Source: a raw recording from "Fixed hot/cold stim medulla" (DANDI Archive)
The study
The authors image live larval zebrafish while the water flowing past them is warmed and cooled, and ask how neurons of the medulla represent hot and cold stimuli. Optical planes through the hindbrain were recorded one after another, each in its own run of the same temperature sequence.

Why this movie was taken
It is one plane (index 0) of fish 62 (5 days post fertilisation, nac -/-; Elavl3-H2B:GCaMP6s), one recording of many and not chosen for its content. The plane was aimed at the medulla, but the field can include neighbouring regions. The indicator sits in neuronal nuclei: each small spot is a nucleus, brighter when its neuron is active. Single grey panel, 0-1068 s, 171 frames, each a 6.3 s average, so brief events are blurred; 0.893 µm pixels; fixed contrast; no motion or bleaching correction; the plane may drift and the picture may be rotated or mirrored. Approximate temperatures: about 24 °C at start; cooling 37-88 s; warming 88-115, 143-168 and 204-229 s (to 30.7); cooling 315-422 s, then drift to 19.0 by 504 s; warming 504-560 and 636-676 s; cooling 742-817 and 882-929 s; warming 976-1017 s; slight cooling 1034-1057 s; slight warming to the end.

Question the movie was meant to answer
Does nuclear fluorescence change with water temperature, and if so in which cells, when and in which direction?

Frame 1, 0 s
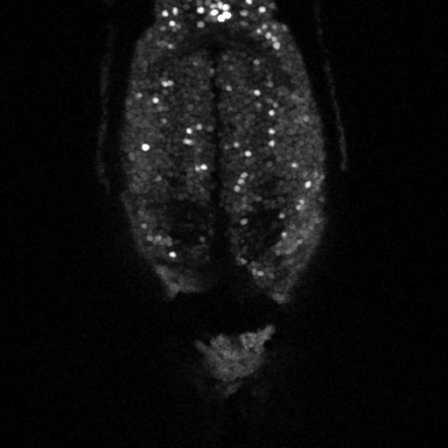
The tissue is the brain of a five-day zebrafish larva, transparent enough in this pigment-poor line for imaging through intact skin. Densely packed neurons form two mirrored halves on either side of a dark midline gap, with a narrower group at one end containing many bright nuclei. At the opposite end a dark gap separates a hazier mass without clear nuclei. Orientation and depth are uncertain, so I would not assign every part to the medulla.

From other work in larval zebrafish, skin temperature is sensed by trigeminal and other somatosensory neurons. Trigeminal axons enter the hindbrain, where neurons can represent warming, cooling or temperature level, and downstream circuits adjust swimming. Calcium entering during firing brightens the nuclear GCaMP6s, which reports activity slowly, over seconds. The coming sequence tests which neurons follow warming, which follow cooling, and whether they respond to change or to absolute temperature.

The fish is now at about 24 °C, before the first cooling at 37 s. Most nuclei are dim, while scattered bright ones occur in both halves, suggesting sparse baseline activity. Some may simply express more indicator or hold high resting calcium, and one frame cannot separate these. None can yet be called thermosensitive; that needs brightness changes locked to the stimulus.

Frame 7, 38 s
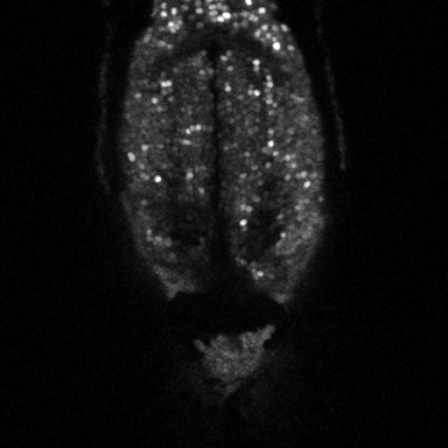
Over the first half-minute at steady temperature, activity runs down. Several bright nuclei beside the midline, including an oblique trio in one half, fade within about 13 s, so their brightness was calcium from recent firing, perhaps a swim or a start-of-recording disturbance. Others stay bright throughout, so they are either tonically active or rich in indicator.

At 38 s, many neurons brighten together in a single frame: in both halves, in a row along one lateral column, and strongly in the narrower group at the end. The fine pattern of dim nuclei also smears and stops matching the previous frame, so the tissue moved. The fish probably swam, and a momentary plane shift may exaggerate the recruitment.

Cooling starts at about 37 s, making a cold or flow-onset response possible, but the water has barely cooled. A small cluster near the midline was also bright at 0 s without cooling, although the upper column was not. A movement-linked motor or arousal event is the simplest reading. Cold sensitivity would need these cells to respond again at later coolings.

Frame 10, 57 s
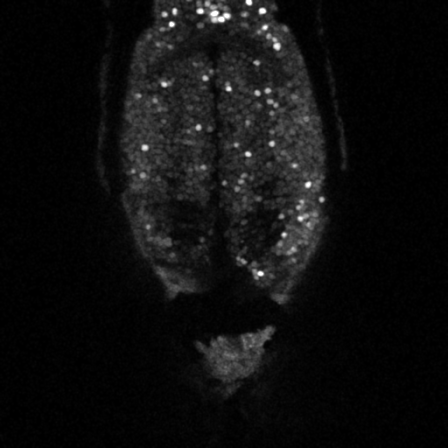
A second group of neurons fires after the first, while many of the first group fall silent as the water keeps cooling. By 44 s a tight trio beside the midline in one half and a few cells in the other half are bright; by 57 s the trio has nearly faded. This rise and slow fall fits a brief burst filtered by nuclear calcium and GCaMP6s kinetics, rather than firing sustained by cold. The trio appears to be the one that faded after 0 s, before any cooling, so a motor or arousal event remains more likely, though swimming is not visible here.

A different pattern builds along the outer edge of one half, toward the end facing the hazy mass. Several neurons brighten there by 50 s and remain bright at 57 s, with little matching change on the other side. These are better candidates for a cooling response, but one-sided activity could also reflect turning or a tilted plane. Their behaviour when warming begins at 88 s will be informative.

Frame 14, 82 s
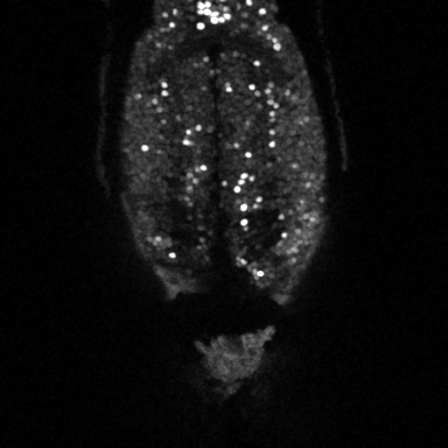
A larger, two-sided ensemble fires late in the cooling. The neurons are quiet at 63 s, a few begin to brighten at 69 s, and by 75 s cells flank the midline in both halves, joined by the lateral column and the narrow end group. The oblique midline trio, nearly dark at 63 s, is bright again as part of a row of about ten neurons reaching toward the hazy mass, most of them strongest at 82 s. The surrounding dim nuclei stay in place, so this is neural recruitment rather than a plane shift.

The row rises about fourfold as the water falls below roughly 22 °C, and several of its members were dim in the earlier bursts. That makes it a candidate for cold level, with a threshold-like onset faster than the cooling itself. The trio's activity at 0 and 44 s, in warmer water, shows that cold is not its only trigger, so a motor or arousal event remains possible.

The one-sided outer-edge cells are mostly dimmer by 82 s, before warming begins. That weakens the case for a sustained cold-level signal there, though an adapting cooling response remains possible.

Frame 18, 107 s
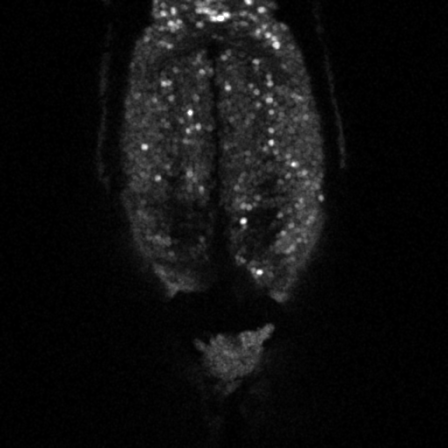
The late-cooling ensemble winds down as warming begins at 88 s, but at different rates. The lateral column and many cells in the opposite half fade by 94-101 s, whereas the midline row, including the oblique trio and the very bright cells nearer the hazy mass, stays near its peak to 94 s, dims at 101 s and falls by half at 107 s, as the water passes about 22-23 °C. Its activity thus spans the coldest water and ends with rewarming, as a cold-level signal would, although spontaneous decay could still explain one cycle.

One neuron toward the outer edge of the column-bearing half brightens from about 94 to 107 s, making it a tentative warming candidate. A cell near the midline in the other half lights up at 101 s.

At 107 s several column cells brighten again while nuclei smear and the narrow end group changes appearance, so the fish probably moved. This fits a motor role for the column. A plane shift may sharpen the row's loss, but its decline had already begun at 101 s. Repeat warming at 143 s will test the candidate.

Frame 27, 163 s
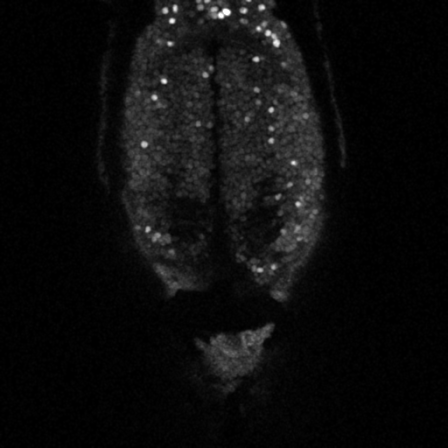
A recurring ensemble fires with a second movement, with little sign of a cell that tracks warming. After 107 s the column and cells in the opposite half fade until both halves are mostly quiet at 138 s. Nuclei smear again at 144 s as the fish moves, and by 151 s many of the same cells are bright on both sides; most have dimmed by 163 s although warming continues. This strengthens the motor or arousal reading, though a brief plane shift could contribute. The movement falls almost on warming onset (143 s), so the stimulus or flow may have triggered it, or this may be chance.

The tentative warming cell stays bright through the 115-143 s pause and shows no obvious step at re-warming, so it is either persistently active or follows temperature level. One cell bordering the dark zone in the column-bearing half flares at 144-151 s and fades.

In the opposite half, an outer cluster toward the hazy mass brightens from 126 s and persists. It started between warmings, so it might report a warmer state or slow drift; cooling at 315 s will test it.

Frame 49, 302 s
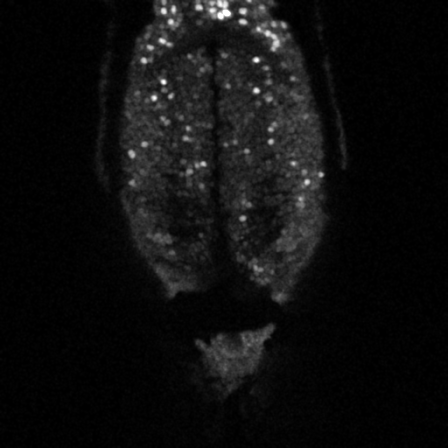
Neurons near the narrow end switch on with the warm series and stay on, while other cells fire only in brief episodes. In the column-bearing half, a neuron faint at 163 s and a brighter neighbour both step up at 170-176 s, as water reaches about 27-28 °C, and remain high through 302 s. Cells flanking the narrow group on that side rise at the same time. A matching cluster in the opposite half stays dim until about 201 s, then roughly triples by 239 s as the water reaches 31 °C. Such lasting, two-sided elevation makes them warm-level candidates. A temperature-linked plane shift could contribute, because the fine tissue pattern at that end also changes; cooling at 315 s should discriminate.

Midline-flanking cells light up in both halves at 188 s, but this frame is smeared, as are those at 170, 207 and 226 s. The fish probably moves repeatedly during the warm series and then lies quieter at steady heat, with another movement near 302 s when many episodic cells recur. Motor or arousal state therefore fits these cells better than temperature.

The outer cluster toward the hazy mass, which I suggested might report warmth, faded by 188 s and stayed dim at the warmest temperatures, so that idea now looks wrong.

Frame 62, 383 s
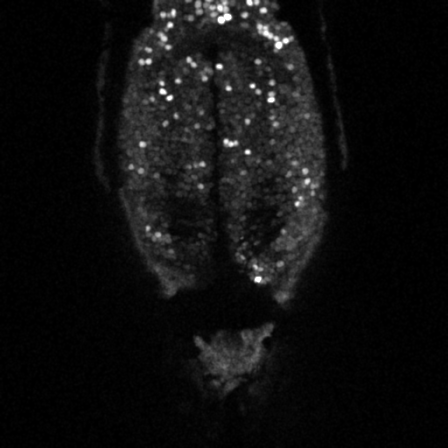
Cooling from 315 s first meets a quiet network. The episodic neurons are already silent at 314 s, so cold did not switch them off, and they stay dark until 364 s. At 371 s both halves and the lateral column brighten in a frame where the tissue also moves; by 383 s the column's end nearer the narrow group and a transverse trio beside the midline are brightest. This trio lies nearer the narrow group than the oblique trio of the first cooling, which, with the rest of its row, stays dim at about 24 °C. A movement-linked motor or arousal event fits the burst better than direct temperature coding. The row's silence during fast cooling argues that it does not signal cooling rate.

The warm-level candidates hold better. Two in the half opposite the column fade progressively from 314 s, while the neuron near the narrow end and its bright neighbour stay high until 358 s and are clearly dimmer by 383 s, as falling temperature predicts.

Neurons flanking the narrow group brighten during early cooling and are still bright at 383 s, so they do not simply follow warmth; hysteresis or a slow plane shift could explain this. A pair near the midline in the half opposite the column rises from about 327 s, before the ensemble, making it a cooling candidate to test at 742 s.

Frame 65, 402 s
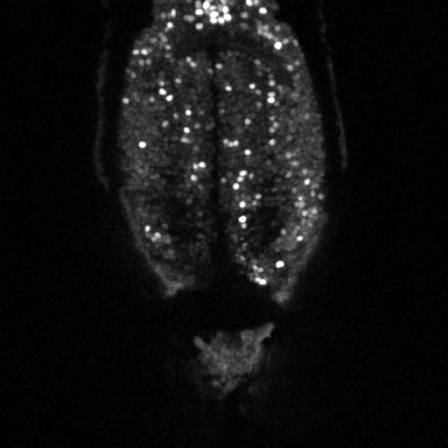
The midline row returns as the water cools through about 23 °C. It is dim at 390 s, partly bright at 396 s and at full strength by 402 s, from the oblique trio to the cells toward the hazy mass. These are the same neurons that filled the end of the first cooling, and they switch on at a similar temperature although the water started much warmer. Their rise within about 12 s is faster than the cooling, so they probably cross a threshold rather than scale smoothly with temperature. The surrounding dim nuclei stay in place, so this is neural recruitment, not a plane shift. Neurons beside the midline in the other half rise with them. A motor or arousal trigger in deepening cold remains possible.

The episodic cells continue alongside: the transverse trio dims at 390 s and revives at 396-402 s with the upper column.

The cooling-candidate pair starts to fade from its earlier peak, although the water is still cooling, which weakens it. More outer-edge cells of the column-bearing half light up toward the hazy mass, a region that also became active in the first cooling. Several cells flanking the narrow group fade, so their lasting brightness was not permanent.

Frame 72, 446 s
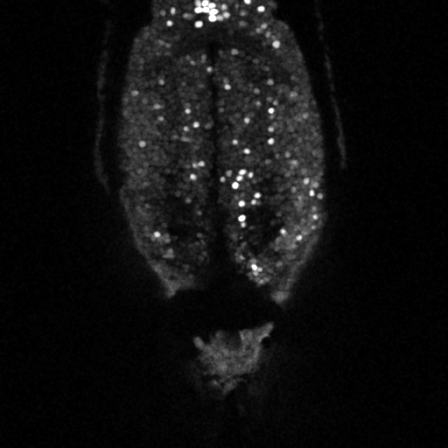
The episodic cells subside while the midline row holds, as rapid cooling ends at 422 s. The transverse trio loses most of its signal between 402 and 415 s and many outer cells in the other half fade, while the column's lower cells brighten. The tissue barely shifts over these frames, so this is mainly firing that stops while nuclear calcium clears.

The row stays within a few percent of its peak through 446 s, with partners beside the midline in the other half. Firing sustained by cold explains this well, since the water has settled near 20 °C; a lasting motor or arousal state would have to outlive the surrounding episode. The cooling-candidate pair falls to less than half its earlier brightness, so it follows neither cold level nor continued cooling. The warm-level candidates near the narrow end are now at less than half their warm brightness, as expected if they report warmth.

A lone lateral cell in the half opposite the column and a bright cell near the dark gap in the column-bearing half fade after 427-433 s. These might follow cooling rate, though ordinary decay fits too. Outer-edge neurons of the column-bearing half quieten, then brighten again at 433-440 s; their episodic timing argues against a steady temperature readout.

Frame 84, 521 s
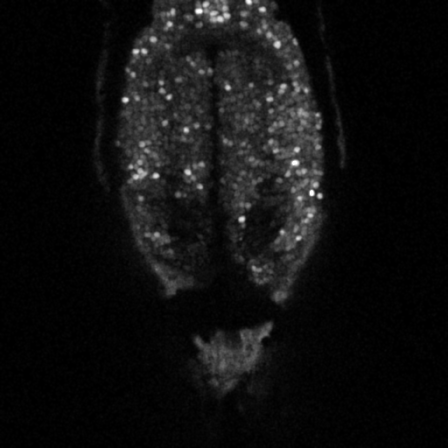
Activity shifts from the midline to the outer edges as the water passes its coldest point and rewarms. The longitudinal midline row remains far above its warm-water brightness until 503 s, outlasting the ordinary episodes, although it sags by about a quarter and individual members drop out, probably through adaptation. It then falls steeply between 503 and 515 s, around the start of warming at 504 s and before any tissue movement. Cold-sustained firing fits this; because the water is still about 20 °C, the switch to warming itself may help silence the row. The end of a long motor or arousal state is the alternative. Beside the midline in the other half, a neighbour of the row's partners switches on by 471-484 s, near the coldest water, and starts to fade by 521 s.

At 521 s, about 17 s into warming, many outer-edge neurons brighten in both halves, the broadest lateral recruitment so far. They could be responding to rapid warming from cold, or to an arousal or motor event. However, the whole tissue pattern smears at the same moment, so movement and a plane shift probably contribute. Their persistence, and warming at 636 s, will help decide.

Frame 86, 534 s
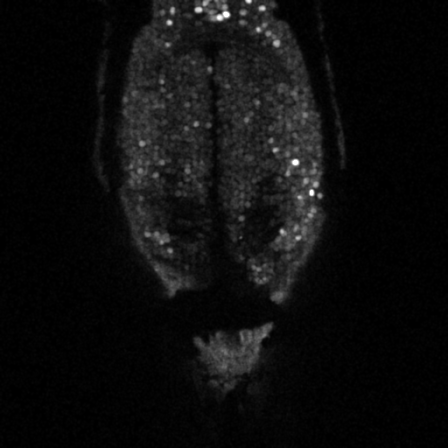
The broad lateral ensemble proves short-lived, shutting down while the water is still warming. At 528 s many of its neurons are still bright, although cells at the outer edge near the narrow group are already fading. By 534 s most neurons along both sides of the midline and much of the lateral tissue have gone dim. This failure to persist rules against a sustained warming or warm-level signal in most of these cells. A transient response to the start of warming remains possible, as does another motor or arousal event.

Such a synchronous drop is fast for nuclear GCaMP6s. Several nuclei can be followed in place, so it is probably partly a real fall in calcium, with a small plane shift exaggerating it.

Silencing is selective. Outer-edge neurons toward the hazy mass in one half, a small lateral cluster in the other and much of the narrow end group stay bright. These cells may be tonically active or warming-responsive; the end of warming at 560 s will test this.

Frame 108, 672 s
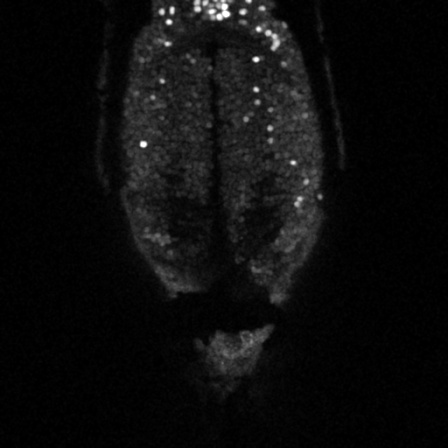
A longitudinal group in the lateral column takes over from the brief lateral ensemble and stays active for nearly two minutes. Three of its cells are visible at 559 s, as warming ends, and brighten after the 578 s burst. They show no step when rewarming starts at 636 s, so they are unlikely to code warming rate; a lasting premotor or arousal state fits.

Two neurons nearer the narrow group and medial to the column behave differently. Modest through the pause near 25 °C, they step up between 641 and 653 s and are very bright by 672 s, at nearly 30 °C. They are the pair near the narrow end that rose in the first warm series and dimmed in the long cooling. Cells flanking the narrow group also brighten from 653 s, in the opposite half by 666-672 s. This second cycle strengthens them as warm-level neurons, although movement at 647-666 s and a plane shift may exaggerate the change.

The brightest outer-edge cells faded by 559 s, before warming stopped, so most do not hold a warm-level signal. No broad lateral recruitment like that at 521 s appears at 647 or 672 s, weakening a general warming response.

A wider two-sided burst at 578 s, with a movement, largely subsides by 603 s. The midline row stays silent throughout.

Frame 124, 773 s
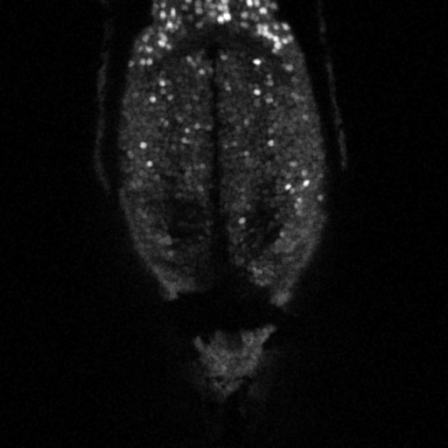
The warm-level set stays on through the warm pause and only begins to weaken as the water cools from 742 s. The two neurons near the narrow end hold their brightness from about 678 s to 754 s and are dimmer by 773 s, and the cells flanking the narrow group, which had risen as water passed 28-30 °C, stay bright. At 773 s the water is still near 28 °C, so persistence in early cooling does not argue against warmth coding. A plane shift linked to temperature remains possible at that end.

The episodic network stays sparse, then grows slightly busier. Several neurons near the midline in one half light up by 754 s, but the same cells had already brightened at 691 s and faded by 704 s, at steady temperature, so cooling is not needed to fire them. By 773 s weak activity spreads through both halves. The midline row remains silent despite renewed cooling, as expected if it needs colder water.

Two neighbouring lateral neurons in the half opposite the column change in opposite directions: a very bright one, steady from 672 to 754 s, dims by 773 s, while one beside it brightens. These are tentative warm and cold candidates, to be tested at 882 s.

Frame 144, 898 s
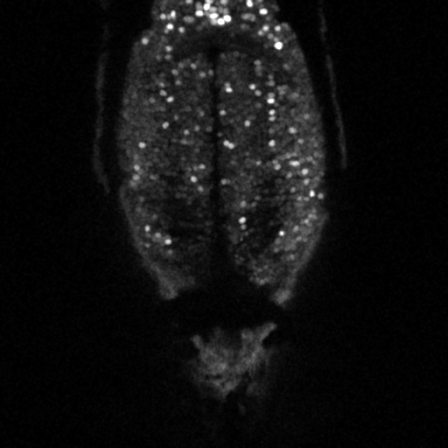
The same two-sided ensemble fires twice, separated by near silence. Activity is sparse at 792 s despite continuing cooling. By 817 s, as cooling ends, matching groups brighten in both halves, followed at 836 s by more cells beside the midline. Most are dark at 854-880 s, then many of the same cells return at 898 s, within 16 s of renewed cooling, joined by a longitudinal column and outer-edge neurons. That frame is strongly smeared, so the fish moved; the delays fit recurring motor or arousal activity, and a plane shift probably adds to the recruitment.

The midline row stays largely silent through the whole cooling from 30 to 24 °C, apart from one member, and is only beginning to rise at 898 s, near 23 °C. It therefore does not signal cooling rate. The warm-level neurons near the narrow end, and the cells flanking the narrow group, fade progressively to low levels by 854-880 s, completing a second cycle.

The lateral warm/cold candidates fail: both are dim at 792 s during cooling, and only one returns, brightening with the ensemble at 817 and 898 s. A small outer cluster near the dark gap in the same half brightens by 836 s and remains bright at 880-898 s, so it may report cold level; warming at 976 s will test it.

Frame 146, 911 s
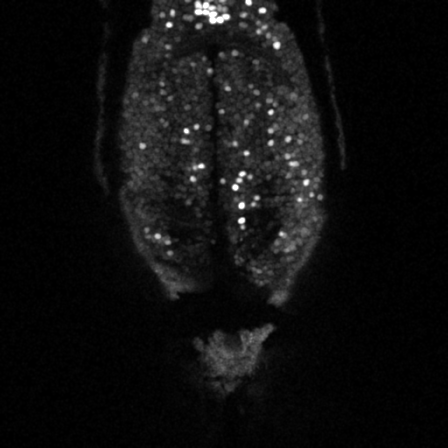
The midline row switches on for a third time as the water cools through about 23 °C. It is still mostly dim at 898 s, bright at 905 s and near full strength at 911 s, from the oblique trio to the cells toward the hazy mass, with partners lighting up across the midline. These are the same neurons that filled the cold ends of the first two deep coolings, and they stayed largely quiet during the preceding cooling to 24 °C. A cold-level threshold explains this better than a staged motor sequence, although the row also fired at 0 and 44 s in warmer water, so other inputs can drive it.

Meanwhile the episodic cells that brightened at 898 s wane: the column's cells nearest the narrow group and many outer neurons in the opposite half fade, while the lower column persists and strengthens. The fading group and the rising row therefore look like two processes that overlap, not one handing over to the other. The tissue is still settling after the movement at 898 s, which may account for some swaps.

The outer cluster opposite the column, near the dark gap, stays active, but its brightest cell changes. That leaves it a possible cold-level candidate, though not a steady readout cell by cell.

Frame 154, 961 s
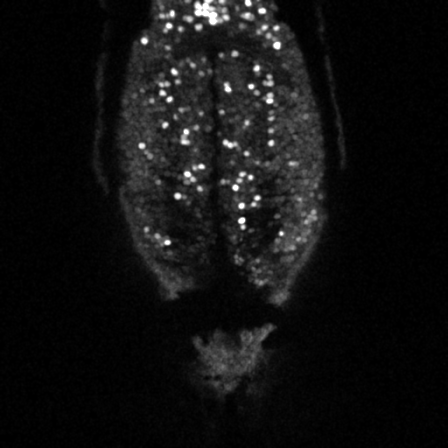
The two-sided ensemble fires twice more, the second time without any temperature change to drive it. At 917-924 s the transverse midline trio, the column's cells nearest the narrow group and matching neurons opposite brighten together, starting in a frame where the tissue moves. Most fade by 936-942 s, around the end of cooling at 929 s, but at 961 s many of the same cells return strongly. Temperature should then be cold but steady, 15 s before warming, so a recurring motor or arousal state fits better than a response to cooling rate. Small plane shifts may contribute.

The midline row toward the hazy mass ignores these bursts: it stays within a few percent of its peak from 911 to 961 s while the episodic cells rise and fall severalfold. With the same sustained state in the earlier deep coolings, cold-sustained firing is now the better reading, although a lasting premotor state remains possible. The lower column is also bright between bursts. Outer-edge neurons in that half dim from 917 to 942 s and mostly stay out of the 961 s burst, so they might follow cooling rate, though decay is possible. The opposite outer cluster near the dark gap persists, still awaiting the warming test.

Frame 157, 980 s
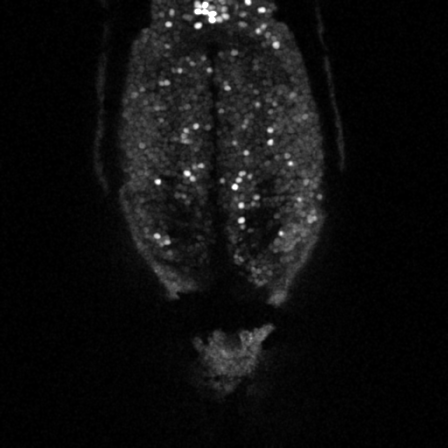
The 961 s burst dies away, and most of the decline comes before warming starts at 976 s. Neurons in both halves, the column's cells toward the narrow group, and the midline trio already dim at 967 s and are faint or lost by 974-980 s. Warming therefore did not start this silencing. The smooth fading of nuclei that stay in place fits firing that has stopped while nuclear calcium clears, more than a plane shift.

The decline is selective: the column's two lower cells and the midline row toward the hazy mass stay bright, so they probably keep firing. They remain candidates for cold-sustained or lasting premotor activity, since the current frame is only about 4 s into warming.

One lateral neuron opposite the column brightens steadily from 967 to 980 s, starting before warming, so temperature rise cannot be its trigger. In the outer cluster near the dark gap, some cells dim while one strengthens, again unlike a uniform cold-level readout. The rest of the warming, to 1017 s, is the real test.

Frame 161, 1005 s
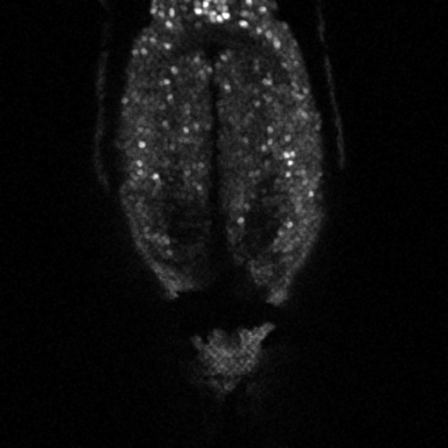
Rewarming silences the midline row for the third time, then a lateral population lights up. The row drops by about half by 986 s, some 10 s into warming, and reaches its warm-water baseline by 999 s, with the tissue steady. The same row went quiet at 101-113 s and around 503-528 s, each time soon after warming began from about 20 °C, which makes it the strongest cold-level group here. It turns off in water at about 20-22 °C, slightly colder than where it turns on, so the direction of change may matter too. The column's two lower cells follow more slowly, weakening by 999 s, and the opposite outer cluster near the dark gap also dims. One cell near the midline toward the hazy mass flares at 986-993 s and fades, so silencing is not uniform.

At 1005 s, outer-edge neurons brighten in both halves, including a cluster around one steadily bright lateral cell in the column-bearing half. The same lateral recruitment occurred at 521 s, also during rewarming from cold, so a delayed warming response becomes more plausible than I allowed. Smeared nuclei and a changed narrow group suggest movement, however, so a swim and plane shift probably contribute.

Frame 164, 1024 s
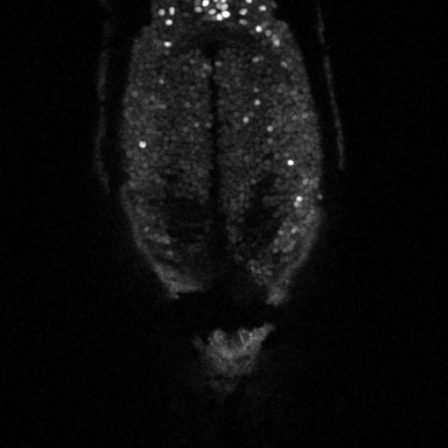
The broad lateral ensemble shuts down while the water is still warming, so it does not encode sustained warming or warm level. By 1011 s, one frame after its peak, most outer-edge and mid-lateral neurons in both halves are dim, including neighbours of the steadily bright lateral cell in the column-bearing half. The same collapse occurred at 534 s. So abrupt a loss is faster than nuclear GCaMP6s usually decays, and nuclei and hazy mass sharpen together, so recovery from a movement-related plane shift probably explains much of it. I therefore rate the delayed warming response suggested at 1005 s lower.

A sparse set remains. Two neurons flanking the midline near the narrow group are bright at 1011-1018 s, then fade. Two cells between midline and column stay bright. So does one lateral cell in each half; the one in the column-bearing half is steady, but the one opposite climbs to its peak during this warming, so it is not simply tonic. In the column-bearing half, an outer neuron toward the dark gap strengthens through the end of warming at 1017 s, so it might report warmth or merely a late burst. The midline row is back at baseline, as expected of cold-level cells above 23 °C.

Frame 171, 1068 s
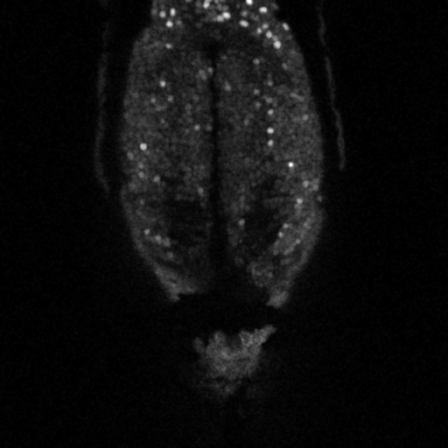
The lateral column is recruited again, slowly this time. One or two of its cells were active at 1024-1030 s; a neighbour strengthens by 1037 s, more join by 1043-1049 s, and a short row is still bright at 1068 s. The rise begins near the onset of slight cooling (1034 s) but outlasts it, and nuclei smear at 1043 s as the fish probably moves. A premotor or arousal episode therefore remains likelier than a temperature readout.

Neurons flanking the narrow group brighten by 1055 s. A cell beside the midline opposite the column is brilliant at 1055-1062 s, then vanishes as tissue smears again at 1068 s, too abruptly for calcium decay alone, so plane shift probably contributes.

The lateral cell opposite the column, which brightened during warming, dims sharply at 1043 s and partly recovers. The possible warmth-reporting outer neuron dims by 1055 s and partly recovers, weakly fitting temperature. The midline row stays quiet: this cooling reaches only about 25.5 °C, well above the 22-23 °C at which the row switched on in all three deep coolings. Its silence therefore agrees with cold-level coding and again speaks against coding of cooling as such.

